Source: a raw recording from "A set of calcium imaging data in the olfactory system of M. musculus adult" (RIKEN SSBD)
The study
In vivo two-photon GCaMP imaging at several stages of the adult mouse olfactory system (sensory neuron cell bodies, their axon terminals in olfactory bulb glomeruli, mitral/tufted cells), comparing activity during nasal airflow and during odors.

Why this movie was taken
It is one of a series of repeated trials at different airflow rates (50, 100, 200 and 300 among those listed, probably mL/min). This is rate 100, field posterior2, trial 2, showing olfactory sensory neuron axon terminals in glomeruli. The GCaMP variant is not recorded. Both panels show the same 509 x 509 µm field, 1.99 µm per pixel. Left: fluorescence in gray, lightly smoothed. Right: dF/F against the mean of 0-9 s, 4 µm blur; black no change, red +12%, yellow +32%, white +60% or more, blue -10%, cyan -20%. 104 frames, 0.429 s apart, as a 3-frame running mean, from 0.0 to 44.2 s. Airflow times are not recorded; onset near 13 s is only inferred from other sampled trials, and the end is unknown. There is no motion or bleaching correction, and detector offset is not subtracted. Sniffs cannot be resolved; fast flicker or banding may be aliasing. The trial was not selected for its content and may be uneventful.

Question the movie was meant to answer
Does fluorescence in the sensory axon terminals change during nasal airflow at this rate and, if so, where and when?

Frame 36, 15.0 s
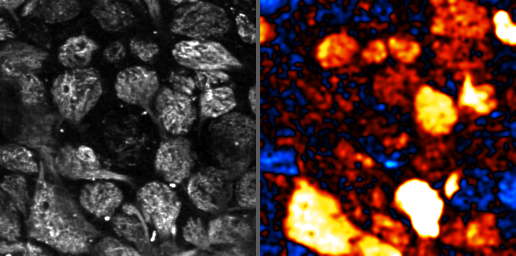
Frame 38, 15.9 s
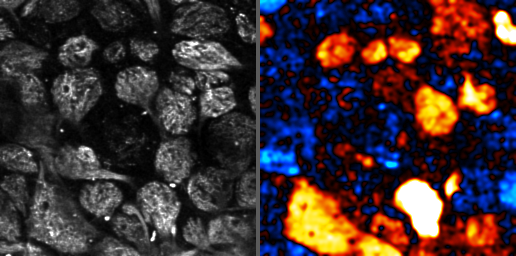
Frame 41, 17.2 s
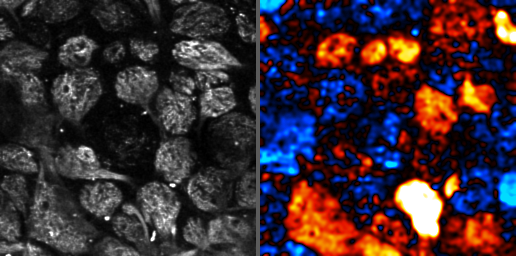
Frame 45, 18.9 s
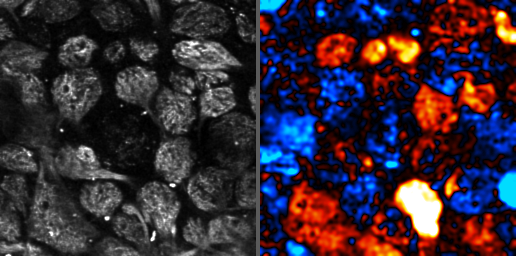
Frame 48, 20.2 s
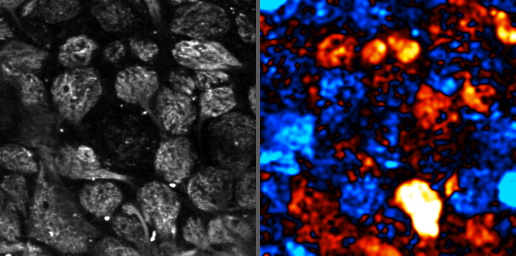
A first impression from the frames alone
A sensory-input glomerulus is suppressed during the response, then gives a slow off-type rise. Seen: this glomerulus sits near -13% while others respond, crosses baseline at about 25.3 s, reaches about +32% by 28 s, holds for about 4 s and decays to about 8% at 44.2 s. The start coincides with the fast fall of the responders. Notes record the same sequence in all six trials examined. Known: airflow responses in sensory neurons are usually described as excitation, while off-type excitation could come from rebound firing, release from presynaptic inhibition or a receptor driven by changing flow. Inference: the slow decay, against a much faster clearance in the lower-central responder, favours continued firing in one receptor channel that signals the end of airflow. A delayed response to airflow or to an odor trace is not excluded.

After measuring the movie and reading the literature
One smell-input spot brightens as responses end
In one field of one mouse, the nerve endings of one smell-input cluster dimmed while other clusters responded to nasal airflow and brightened once those responses fell (6 of 6 trials), going clearly above the starting level in 5 of 6; the cause, and whether the trigger is the airflow stopping, are untested.

Tests first. No valve log, varied duration, reference dye, z-stack or receptor block exists in these files, so neither airflow-offset locking nor mechanism can be tested.

What is seen: most responsive glomeruli brighten from about 13.5 s and fall quickly from about 23.2 s. One left-edge glomerulus does the reverse. In the main trial its sensory terminals fall to about -20%, turn sharply upward at 24.0 s, reach +42% by 28 s, hold for about 4 s and decay with a time constant of about 11 s, against 3.5 s for the strongest responder. Dip and upward step appear in 6 of 6 movies; a clear overshoot in 5 of 6, being lost at rate 300. Of 20 segmented regions only this one combines dip and overshoot.

In-plane motion, clipping, black level and the 3-frame mean do not produce it. Axial focus is less well excluded: relative contrast falls during the rise, resting texture differs between trials (r 0.80-0.97) and specks vary in some trials. The sharp glomerular boundary and quiet neighbours still make focus unlikely for the within-trial sequence.

Several measurements weaken the first reader's 'off-type' reading. In 3 of 6 trials the dip eases before the responders fall. The lag after their fall is 0.4-0.8 s at rates 50-100 but about 2 s at 300. Resting fluorescence climbs from 51 to 107 across the rate series and the overshoot shrinks as it climbs (r -0.92, n=6); the absolute overshoot shows this less firmly (Spearman -0.77, p 0.07). Within rate 100, resting level goes 60, 74, 83 and overshoot 48, 41, 25%, so rate is not the only factor. Two other areas drift downward.

I favour a tonically active receptor channel that flow lowers and that overshoots when flow ends, through returning ligand on de-adapted cells or direct flow gating. Release from presynaptic inhibition is weaker: the right-edge glomerulus dips more in 6 of 6 movies without overshoot. A late onset or odor response remains possible, though faster flow delays the step instead of advancing it. 'Continued firing' is one reading of a slow calcium decay.

The source paper could not be read. Nearest opened work: lateral-bulb sensory glomeruli driven up by negative and down by positive pressure in clean air, not observed in dorsal bulb (PMC6768483); persistent inverted off-responses are known in mitral/tufted cells (PMC13066794). Left as new is one glomerulus's suppression-then-overshoot: a lead, not a class.

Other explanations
1. Delayed response to airflow onset or a late odor trace, about 20%. For: fixed inferred duration; early easing in 3 of 6. Against: sharp break soon after the responders' fall at 50-100; faster flow gives a later break (24.0, 24.9, 25.3 s at 100, 200, 300), opposite to simple transport.
2. Release from presynaptic inhibition (GABA-B/D2), about 13%. For: dip runs while neighbours are active. Against: the right-edge glomerulus dips more in 6 of 6 movies (-34 to -47%) and the dim area in 5 of 6, neither overshoots, so a dip is not sufficient. A special tonic brake here is not excluded.
3. Pressure transient or resumed breathing at flow end, about 10%. For: flow-change-driven lateral-bulb sensory glomeruli are published. Against: slow plateau; preceding dip.
4. Focus or tissue movement, about 6%. For: contrast falls during the rise, resting texture changes between trials, no z data. Against: sharp, glomerulus-bounded step, shifts 0.25 px or less, quiet neighbours. More likely for the between-trial climb than for the within-trial sequence.
5. pH, blood or reporter effect, about 1%. Against: 1 of 20 regions.

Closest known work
Nearest, PMC6768483 (opened, passages read): OMP-Cre GCaMP6f sensory glomeruli in lateral bulb respond after odor delivery and, in clean air, positively to negative pressure (vacuum on) and negatively to positive pressure. Same: sensory terminals, opposite signs to flow or pressure change. Different: ventral lateral bulb, reported not observed in dorsal bulb, where mild suppression was seen; no long overshoot after suppression in the passages read. Left as new: suppression followed by a multi-second overshoot in one glomerulus of this field, and its loss at high resting level or high flow.
PMC13066794 (opened): persistent inverted OFF responses after odor in mouse mitral/tufted dendrites; argues sensory inhibition is unlikely to be the sole cause. Postsynaptic, odor.
PMC13116878 (opened): glomerulus-specific tonic basal activity partly driven by airflow; no flow-off rebound in the passages read.
PMC8059884, PMC8578712 (opened): suppressive and prolonged glutamate or mitral/tufted signals to odor; mitral/tufted suppression persists under GABA-B block.
PMC7335155 (opened): mixture antagonism in sensory neurons.
Not opened: Inagaki et al. 2020 (sensory-neuron inhibition; by citation only); PMC6596515 (airflow maps; not in the open collection).

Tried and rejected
In-plane movement. Clipping and black-level choice. Two abutting structures for dip and rise. Generic rebound of suppressed glomeruli. Averaging, display or excerpting: a 3-frame (1.3 s) running mean can blur a break but not create a 10 s plateau; gamma and offset alter percentages, not signs; the 0-9 s baseline is flat in the main trial (-0.03%/s) though not in 50_2 (+0.5%/s) or 200_4 (+0.4%/s); movies are essentially full length (44.2 of 45 s).
Not rejected: axial focus change; a slow between-trial change in plane.
Corrected: my first statements that texture was unchanged and that the lag was 0.8 s in all 50-100 trials (it is 0.4 s at rate 50). The automatic steepest-fall time for 50_2 in a check (18 s) picked an earlier decline and was replaced by the break test. An 8-px block census gave a few isolated hits elsewhere (for example a speckle block at y160, x128 at 200 and 300); the region census gave none.

